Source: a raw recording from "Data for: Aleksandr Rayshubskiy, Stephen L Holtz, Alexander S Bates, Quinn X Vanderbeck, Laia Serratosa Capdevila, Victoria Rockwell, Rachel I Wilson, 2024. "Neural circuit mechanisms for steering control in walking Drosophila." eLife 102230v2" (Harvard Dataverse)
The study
The paper concerns neural circuits for steering in walking Drosophila. This deposit holds 177 two-photon trials of the central complex from four experimental and four control flies. File labels suggest that puffs (presumably ATP) were meant to activate P-EN1 neurons through the channel P2X2 while E-PG compass neurons were imaged.

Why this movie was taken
It is one of the control trials, inferred to carry P2X2 without a P-EN1 driver; it was not chosen for what it shows. Top: green is channel 1, inferred GCaMP6f in E-PG neurons (brighter when calcium rises); magenta is the red detector, source unknown. Bottom: green dF/F of the same field, black-red-yellow-white for 0 to 1.1, relative to each pixel's 20th percentile. 250 frames, 0.2421 s each, 0 to 60.5 s. Inferred puffs at 1.0, 9.2, 17.7, 26.8, 37.6, 45.3, 52.9 and 57.8 s, from an unlabelled channel. Each frame averages 3 volumes of 16 planes, so depths overlap. Smoothed, not motion corrected: brain movement can change dF/F, and mottling in dim recordings is mostly noise. Neuropil, orientation and scale are unknown; walking is not shown.

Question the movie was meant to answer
Does the green signal change in this control fly, where, and is any change related in time to the puffs?

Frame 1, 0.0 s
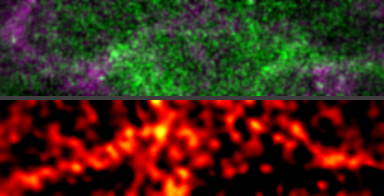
E-PG neurons are the fly's compass cells. In other work, each takes input in a wedge of the ellipsoid body and sends its axon to the protocerebral bridge, and recurrent excitation plus broad inhibition confine activity to a "bump" that tracks heading. P-EN1 neurons receive E-PG input in the bridge and project back to the ellipsoid body with a one-wedge offset, so when the fly turns, the more active side pushes the bump around. P2X2 is an ATP-gated cation channel that flies lack, so ATP should depolarise P-EN1 cells only if they express it. In this presumed control, puffs should not drive the bump through P-EN1; any puff-locked change would point to leaky expression, pressure, tissue movement or the fly's own behaviour.

Now, a second before the first inferred puff, the E-PG population shows weak, diffuse GCaMP signal in two broad lobes flanking a dimmer midline, probably their neurites, though the neuropil is unidentified. Calcium is above each pixel's low baseline along a patchy, sloping band on one side and a shorter stretch on the other, with no single compact bump. These bands partly trace tissue edges, so brain displacement could produce them as readily as ongoing heading activity. One frame cannot separate the two.

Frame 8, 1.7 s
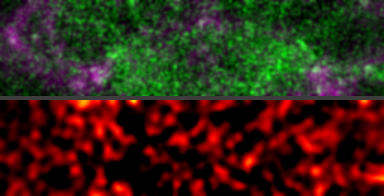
The E-PG population shows no calcium rise after the first inferred puff at 1.0 s, as expected if no P-EN1 cells carry P2X2. Instead, the elevated signal disappears. The narrow band along one lobe's outer border, and along the thin process continuing from it, was already bright before the puff and persisted through 1.2 s. By 1.5 s it had gone, leaving only scattered flicker at 1.7 s.

GCaMP6f usually decays over several hundred milliseconds, so losing an entire edge-following band within about one frame fits the brain settling back into its usual position better than synchronized silencing of E-PG cells. The red-detector patch beside that lobe also shifts slightly, supporting movement. Puff pressure might have caused it, but so might the fly's own motion; one coincidence cannot decide.

The other lobe's broader elevation faded by 0.5 s, before the puff, so that may be spontaneous activity or movement. Both lobes remain diffusely labelled, with no distinct bump.

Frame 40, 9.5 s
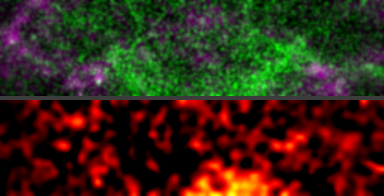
A compact group of E-PG neurites becomes strongly active without a puff, the first good candidate for a compass bump. Just before this, at about 3.4 s, the brain makes its largest shift so far without any matching burst at the midline. Calcium then climbs from 4.6 s at the cropped margin between the midline and one lobe, peaks at about 5.3 s and is weak by 6.3 s. At 6.6–6.8 s a second compact patch is strongest within that lobe, farther from the midline, and by 7.5 s it has gone. The raw GCaMP signal brightens in the same places while the neighbouring red-detector patches stay nearly in place, so calcium explains this better than movement. Activity probably passed between neighbouring E-PG cells as the fly turned, but the dim moment at 6.3 s leaves room for separate bursts. Its loss could mean silencing or a bump leaving the field.

The margin is still quiet at 9.2 s. At 9.5 s, about 0.3 s after the second puff, a broader, weaker rise begins there near the midline while the brain is almost still, so it is probably calcium. It overlaps the area active at 5.3 s, so the E-PG cells there can activate without a puff, and this timing alone does not show a puff response.

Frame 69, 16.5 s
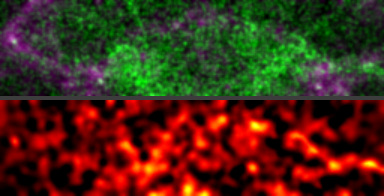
The E-PG rise that began just after the second puff becomes a full burst. By 9.7 s, within half a second of the puff, calcium at the midline margin exceeds the dF/F scale, and raw GCaMP brightens there while the brain barely moves. The activity then drifts across the midline toward the opposite lobe by 10.4 s, weakens, and is gone by 11.9 s, as if the bump moved on to neighbouring E-PG cells. A prompt effect of the puff therefore remains possible.

The same margin then fires again without a puff. It is quiet at 13.1 and 14.1 s, begins to rise at 14.3 s, and by 14.6–15.1 s is about as strong as the earlier burst, 5 s after the second puff and about 3 s before the third. The three margin bursts so far begin about 5 s apart, so the one near the puff also fits an ongoing series, perhaps a bump returning as the fly keeps turning.

By 16.5 s that burst has largely gone, leaving weak, scattered elevation toward the opposite lobe. The band along one lobe's border and the thin process is back, and the red-detector tissue shifts, so movement probably contributes to those edges now.

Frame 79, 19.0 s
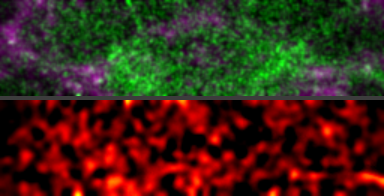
The E-PG population shows no localized calcium rise after the third inferred puff at 17.7 s. No compact bump forms anywhere in view, and by 19.0 s only scattered, noise-like elevation remains, so again nothing suggests that ATP drove the compass through P-EN1.

The brain is probably shifting back and forth. The band along one lobe's border and the thin process beyond it strengthens at 17.0 s, largely disappears at 17.3 s, returns at 17.7 s, weakens, returns at 18.5 s, and is mostly gone at 19.0 s. A thin streak entering the opposite lobe also appears at 17.0 and 18.5 s. Such abrupt loss and return along fine structures suits labelled tissue crossing its resting outline better than repeated E-PG bursts with slow GCaMP decay. The cause could be walking or internal muscle contractions, but neither is visible. Because the band was present before the puff, its 17.7 s return is not evidence of a puff response.

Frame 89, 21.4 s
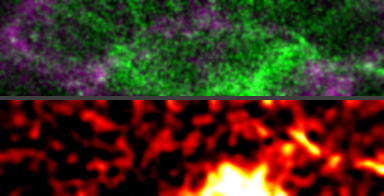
A compact group of E-PG neurites now fires strongly, in the clearest bump-like event so far. Calcium begins to rise at the cropped margin between the midline and one lobe at about 20.7 s, is distinct by 20.9 s, and by 21.4 s has spread and exceeded the top of the dF/F scale. GCaMP also brightens in the raw signal while the opposite lobe stays near baseline, as expected if recurrent excitation sustains one group and broad inhibition restrains the rest, though inhibition itself is not visible.

The rise starts about 3 s after the third puff and well before the fourth, so it is probably ongoing compass activity. The E-PG cells here were active in earlier bursts, so the bump may be revisiting a heading; without walking data that is a guess.

Brain movement probably adds the thin streak on that lobe's outer border at 21.4 s. It explains the broad patch less well, because that patch builds over successive frames while the red-detector tissue shifts only slightly.

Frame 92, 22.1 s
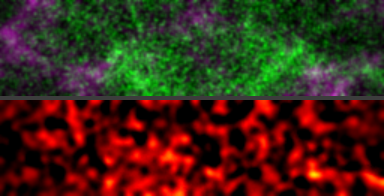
The E-PG burst now shuts down without a puff, ending more than 4 s before the fourth. Calcium at the midline margin falls from above the dF/F scale at 21.4 s to a smaller bright patch at 21.6 s, a moderate one at 21.9 s and near background by 22.1 s. This graded decline fits E-PG firing stopping and GCaMP6f signal decaying, unlike the abrupt loss of the edge bands.

As it fades, the remaining activity shifts across the midline toward the opposite lobe, as it did at 10.2–10.4 s. At 22.1 s that lobe's inner part is slightly brighter in raw GCaMP, with weak, patchy dF/F elevation. The bump may be passing to neighbouring E-PG cells or leaving the field, but the weak signal barely exceeds the mottling, so a completed handover is not shown.

The border streak weakens by 21.9 s and is gone by 22.1 s, while red-detector patches change shape, so the brain probably moved too.

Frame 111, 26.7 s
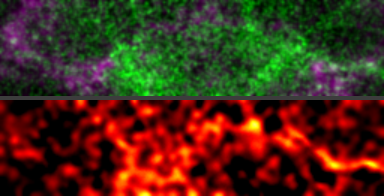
A group of E-PG neurites next to the midline becomes strongly active about a second before the fourth inferred puff, this time on the side opposite the earlier large bursts. The weak elevation left at 22.1 s did not grow, and the E-PG population stayed near baseline through 24.3 s, so no handover followed that burst. By 25.3 s calcium rises patchily along the cropped margin, most clearly near the midline. At 26.0 s it is strong and compact at the inner edge of the opposite lobe, where raw GCaMP also brightens. The bump may have re-entered the field and passed to neighbouring E-PG cells, though a separate burst is possible.

By 26.7 s this activity has weakened and spread, while the border band and thin process on the other lobe have returned, again probably through brain movement. Both precede the puff at 26.8 s, so it will land on an already changing baseline, and neither signal's continuation afterward would by itself indicate a puff response.

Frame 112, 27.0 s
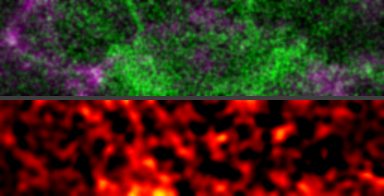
The E-PG population shows no new calcium rise about 0.2 s after the fourth puff. Its main remaining activity is a patch at the cropped inner edge of the lobe that was active at 26.0 s, already elevated before the puff and probably the tail of that burst. One frame is early for ATP to spread and GCaMP6f to respond, so a delayed effect is still possible.

The brain has probably shifted again. The other lobe's border band and thin process, strong at 26.7 s, are almost gone one frame later, too abruptly for GCaMP decay alone. Meanwhile a fine labelled process comes into view entering the opposite lobe, and the nearby red-detector tissue sharpens and changes shape. The small bright spot near the midline has also faded, perhaps for the same reason. Puff pressure could have moved the tissue, as it might have at the first puff, but the band also came and went between puffs, so this timing proves little.

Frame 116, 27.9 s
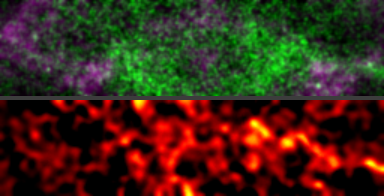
The E-PG burst that preceded the fourth puff finishes decaying, and no sustained rise replaces it. The patch at the inner edge of its lobe persists at 27.2 s and is lost in the mottling by 27.5 s, consistent with these cells falling quiet and GCaMP6f signal decaying. A small patch deeper in that lobe flares at 27.7 s but has dispersed one frame later, too brief to call a bump. By 27.9 s, 1.1 s after the puff, a strong E-PG response should have begun to show, so the delayed effect left open at 27.0 s now looks less likely.

The border band on the other lobe returns in part at 27.5 s and lengthens by 27.9 s, while the fine process entering the first lobe fades and the red-detector patches change shape. The brain is probably shifting back again. Weak patches just inside that border at 27.9 s could be new E-PG activity, but movement could also produce them.

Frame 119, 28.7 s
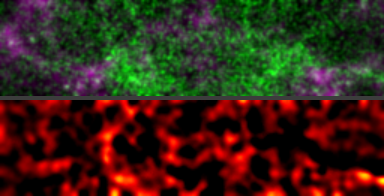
The E-PG population stays without a sustained burst through 1.9 s after the fourth puff, so the delayed response left open at 27.0 s is now unlikely. The weak patches just inside the lobe's border at 27.9 s had broken up by 28.2 s, and no compact bump grew from them. Only weak, scattered elevation remains in both lobes, little above the mottling.

The brain is probably still moving. The border band breaks up at 28.2 s, though one piece near the lobe's inner end stays bright. It is weaker at 28.4 s and gone by 28.7 s, when the remaining elevation on the thin process lies slightly off its earlier line. The red-detector patch beside that lobe narrows, and a faint streak appears along the opposite lobe's outer border. Losing one edge while gaining another would fit a small tissue shift, but that streak is weak and seen in only one frame, so noise is possible.

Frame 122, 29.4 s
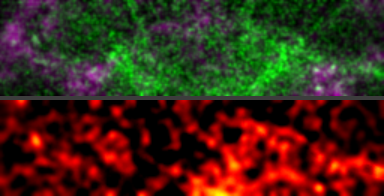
The E-PG population is probably starting another burst, on the side where the earlier large ones occurred. A patch inside the lobe with the border band appears at 28.9 s and breaks up by 29.2 s, when only scattered elevation lies nearer the midline. By 29.4 s calcium is elevated more continuously from the cropped margin beside the midline into that lobe, strongest at the margin, and raw GCaMP also brightens there and along a diagonal band in the lobe. Compass activity may be returning to E-PG cells used before, but one frame does not make a bump.

The rise comes 2.6 s after the fourth puff, close to the 3.0 s after the third and 3.6 s after the first, but the second was followed within 0.3 s. Margin bursts have also begun every 4 to 6 s, so delays like these would arise without any puff effect.

The brain is probably moving too: a fine process entering the opposite lobe sharpens and red-detector patches change shape, so part of the broad elevation may be displaced tissue.

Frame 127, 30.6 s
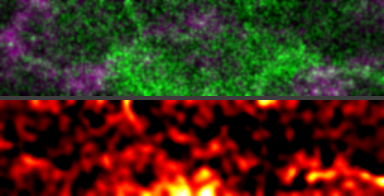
The E-PG burst suspected at 29.4 s is now confirmed: it grows into a sustained, compact bump candidate lasting over a second. Calcium intensifies at the cropped margin by 29.6 s, spans the midline by 29.9 s and exceeds the dF/F scale at 30.1 s. By 30.4 s its peak lies toward the opposite lobe, whose inner part also brightens in raw GCaMP, and by 30.6 s the patch has shrunk and weakened. Meanwhile the broad elevation in the lobe with the border band fades, so activity is concentrating near the midline. Recurrent excitation probably sustains the burst while neighbouring E-PG cells take over as heading changes. Because the crop may cut off part of the bump, its true shift is uncertain.

It peaks over 3 s after the fourth puff and 7 s before the next, so it is probably ongoing activity.

The border band flashes at 30.1 s, and by 30.6 s fine processes brighten near both lobes, so the brain is probably still moving.

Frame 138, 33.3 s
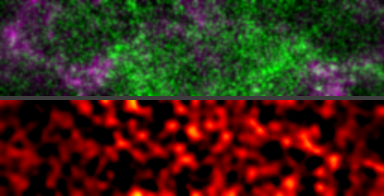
The E-PG burst winds down without a puff and leaves the visible population near baseline by 33.3 s, more than 4 s before the fifth. At 31.1 s calcium is weaker but still spans the midline margin. By 31.6 s only a small patch remains, now on the side of the lobe with the border band, so activity may have passed back to E-PG cells used earlier. It is too weak and too close to the crop edge to establish a heading shift.

The margin is quiet at 32.1 s, but a compact patch returns one frame later, shrinks by 32.8 s and is gone by 33.3 s. GCaMP6f can rise that fast, so a brief second burst is possible. Equally, a bump lying just outside the crop could have slipped in and out of view as the brain moved. Short pieces of the border band and thin process come and go over the same seconds, so movement remains likely.

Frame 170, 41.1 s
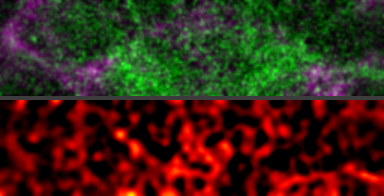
The E-PG population produces its strongest activity so far, starting immediately after a puff. Earlier, the inner part of the lobe opposite the border band was mildly elevated from about 35 s and fired briefly at 36.7–36.9 s, without a puff. The midline margin stays quiet through 37.7 s, and in the next frame, 37.9 s, about 0.3 s after the fifth puff, a patch spanning the midline already exceeds the dF/F scale. It peaks at 38.4 s, stays strong until 39.1 s and fades by 39.9 s, a gradual fall that fits GCaMP6f decay.

The brain is almost still at the onset, so calcium rather than displacement explains it; the border band and thin process flash only later, from 38.4 s. The second puff was followed as promptly by a strong burst at the same margin, whereas the first, third and fourth were not. The margin has also fired repeatedly without puffs, so coincidence with a compass burst is plausible, but leaky P2X2, pressure or a startle turn remain possible.

A small marginal rise at 40.6–40.8 s soon subsides, and by 41.1 s only weak, mottled elevation and part of the thin process remain.

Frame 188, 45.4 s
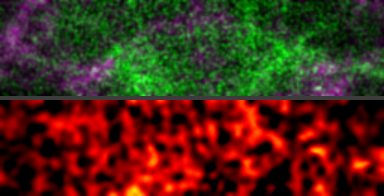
The E-PG population produces another rise without a puff, 6.4 s after the fifth and 1.3 s before the sixth, though weaker than the burst after the fifth. Calcium first appears at 42.5 s as separate patches at the cropped margin on either side of the midline, and is near background at 43.0 s. By 44.0 s a broad patch spans the inner part of the lobe opposite the border band and the midline, with raw GCaMP brightening, and by 44.7 s the compact part has gone, leaving that lobe mildly elevated. Compass activity can therefore produce rises here unprompted.

The brain does move: at 42.5 and 44.0 s it lies displaced toward the cropped edge, which sharpens the fine processes entering the lobes. That direction pushes marginal tissue out of the field rather than bringing new tissue in, so E-PG firing explains the patches better. At 41.8 s it lies displaced the other way, and the border band and thin process flash while the margin shows only a small spot.

At 45.4 s, about 0.1 s after the sixth puff, elevation is weak and scattered, with a small marginal patch. That is too early to judge a response.

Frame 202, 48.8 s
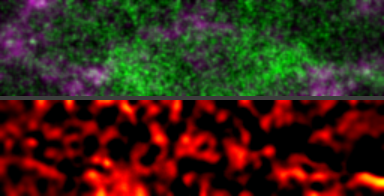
The E-PG population fires briefly about 0.9 s after the sixth puff, in the lobe opposite the border band. A small patch there at 45.9 s becomes a broad, moderate rise by 46.2 s, when raw GCaMP clearly brightens across the inner lobe, and it fades through 46.4 s to scattered flecks by 46.7 s. The brain is nearly still, so this is probably calcium. It is weaker and slower than the burst after the fifth puff, and the same lobe was already mildly elevated after firing without a puff at 44.0 s. Ongoing compass activity can therefore explain it, though an indirect puff effect cannot be excluded, and the movie does not show whether the puff reached the tissue.

No sustained response follows through 3.5 s after the puff. An arc along both lobes' inner borders and across the midline at 47.1 s breaks up by 47.6 s, more like shifted tissue than a compact bump. The brain is probably moving again: a fine process entering one lobe sharpens at 48.4 s, and the thin process beyond that lobe brightens at 48.8 s. The heading bump may be weak or outside the crop; its absence here does not mean compass activity has stopped.

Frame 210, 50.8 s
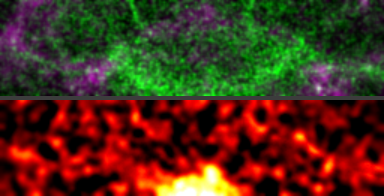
The E-PG population produces another strong rise without a puff, about 5 s after the sixth and over 2 s before the seventh. A weak elevation at the inner edge of the lobe opposite the border band fades by 49.8 s, and the midline margin is still near baseline at 50.1 s. By 50.5 s a broad patch there exceeds the dF/F scale, and raw GCaMP fills the normally dim gap between the lobes. It remains saturated at 50.8 s as its weaker flank in the opposite lobe recedes, so activity may be tightening around the midline E-PG cells, probably a compass bump held by recurrent excitation.

The brain lies close to its usual position during this rise, while it was clearly displaced near 48.8–49.1 s with the margin quiet. Bright tissue sliding in from beyond the crop therefore does not explain the burst well. Its timing shows again that strong bursts like the one after the fifth puff can arise without a puff.

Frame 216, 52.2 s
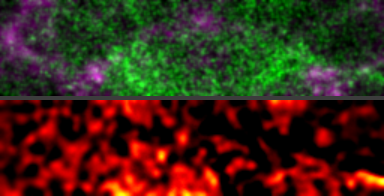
The E-PG burst winds down without a puff, leaving only weak activity by 52.2 s, 0.7 s before the seventh. It first widens across the midline at 51.0 s, when the margin signal is at its highest. Calcium then falls in steps: still strong at 51.3 s, smaller at 51.5 s, moderate at 51.8 s and patchy by 52.0 s, while raw GCaMP dims between the lobes. This graded decline fits E-PG firing subsiding as GCaMP6f decays. The remnant lies mostly toward the lobe opposite the border band, but is too weak to establish a handover.

The brain is shifting slightly too, away from the cropped edge. The border band and thin process join into a line at 51.5 s, and only the thin process stays bright at 52.2 s. A shift in that direction would bring marginal tissue into view rather than remove it, so it cannot account for the fading. The seventh puff will follow a fading burst, so a renewed rise would need careful reading.

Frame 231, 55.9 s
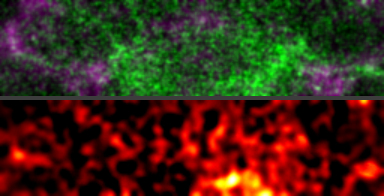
The E-PG population becomes strongly active again by 55.9 s, but 3 s after the seventh puff rather than promptly. Just after that puff, at 53.0 s, the remnant of the last burst has faded, and the margin is still quiet at 53.5 s. At 53.7–54.2 s a modest rise appears between the midline and the lobe opposite the border band. It starts as the brain lies displaced but outlasts that shift, so it is probably weak E-PG firing. At 54.7 s a small spot near the midline exceeds the dF/F scale for one frame. All this has gone by 55.4 s. At 55.9 s a strong, compact rise occupies the margin beside the midline on the border-band side, where raw GCaMP clearly brightens and the brain is nearly still.

The gap before 55.9 s, together with the change of side, allows separate bursts or a bump that left the field and re-entered it as the fly turned.

Strong bursts began within about 0.3 s of the second and fifth puffs, and only weaker rises came within a second of the sixth and seventh; the first, third and fourth had none. Similar bursts arose without puffs, so chance overlap remains plausible and an occasional indirect effect cannot be excluded.

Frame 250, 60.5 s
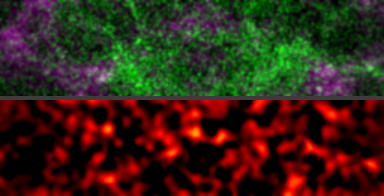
The E-PG population carries its activity across the midline before the eighth puff, in one of the clearest candidate bump shifts here. Calcium starts beside the midline on the border-band side at 55.9 s, is strongest at 56.1–56.4 s as it moves onto the midline, and spans it at 56.6 s. By 57.3 s only a weak remnant is left, lying toward the opposite lobe, whose raw GCaMP stays slightly raised. Neighbouring E-PG cells probably take over as heading changes. The early shift is not explained by movement, because the brain is nearly still then, but it is displaced at 57.3 s, so the last step is less certain.

At 58.1 s, about 0.3 s after the puff, only a small marginal patch appears, and by 58.3 s it has gone. Weak, scattered elevation follows through 60.5 s, including a faint marginal arc at 59.0 s, so the puff evokes no sustained rise.

The E-PG signal therefore changes often in this control, mainly near the midline, but without a consistent relation to the puffs. Ongoing compass activity explains most bursts, and brain movement the flashing edges. The prompt bursts after the second and fifth puffs mean that occasional indirect effects cannot be excluded.

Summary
E-PG compass neurons normally hold heading as a localized bump of calcium activity, which P-EN1 neurons help move during turns. In this presumed control, ATP should not drive P-EN1 cells. The E-PG population alternated between weak, scattered signal and bursts near the midline at the cropped margin. Strong bursts came at 4.6–6.1 s, 9.5–10.9 s, 14.3–15.6 s, 20.7–21.9 s, 29.4–30.6 s, 37.9–39.4 s, 50.5–51.5 s and 55.9–56.9 s. One lobe fired at 6.6–7.0 s, and the other more moderately at 26.0, 36.9, 44.0 and 46.2 s. At 21.4 s the opposite lobe stayed near baseline, and several bursts drifted across the midline as they faded, probably as neighbouring E-PG cells took over. Graded declines, as at 21.4–22.1 s, fit firing subsiding and GCaMP6f decaying. Narrow border bands came and went more abruptly, in step with shifts of the whole brain. By 60.5 s only scattered elevation remained.

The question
Partly answered. The green signal does change, mainly around the midline and the inner parts of both lobes, and these bursts persist after in-plane movement is corrected for. It has no consistent relation to the puffs. Strong bursts occurred well away from them (5.3, 14.8, 21.4, 30.1 and 51.0 s), while the first, third, fourth and eighth brought no prompt rise. Strong bursts did begin within about 0.3 s of the second and fifth, and weaker rises came within a second of the sixth (46.2 s) and seventh (53.9 s). At the midline margin, randomly placed puffs match or exceed the mean rise over the following second only about 3–5% of the time, but about 10% of the time across both lobes. With two of eight puffs carrying the effect, this is suggestive, not established. Inferred puff times, unconfirmed ATP delivery, the crop and unseen behaviour prevent a firm negative.

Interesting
1. The second and fifth puffs were each followed within one or two frames by a strong burst (9.5–9.7 s, 37.9 s), as fast as E-PG activity changes after some puffs in two trials of flies with P2X2 in P-EN1 cells. In a trial of another control fly, one of ten puffs was also followed this promptly. Chance, leaky P2X2, pressure or a startle turn could each explain it; my confidence in any puff effect is low. Pooling all control trials and adding puffs without ATP would test this.

2. Bursts first recur every 4 to 6 s (onsets at 4.6, 9.5, 14.3, 20.7, 25.3 and 29.4 s), later less regularly, and many drift the same way across the midline (9.7–10.4, 21.4–22.1, 25.3–26.7, 29.4–30.4 and 55.9–57.3 s). The fly may be turning mostly one way, with the bump sweeping repeatedly through the visible arc; the 5–7 s activity went the other way. The drift is moderately supported, its cause is a guess. Imaging the whole ring with recorded heading would test it.

3. Border bands follow the brain's shifts closely, but the midline bursts do not: the largest shifts (3.4, 20.2 and 55.2 s) came with a quiet margin, and several bursts began with the brain almost still. Movement therefore explains the edges well and the bursts poorly, although shifts in depth remain untested. A calcium-insensitive fluorophore in E-PG cells would settle this.

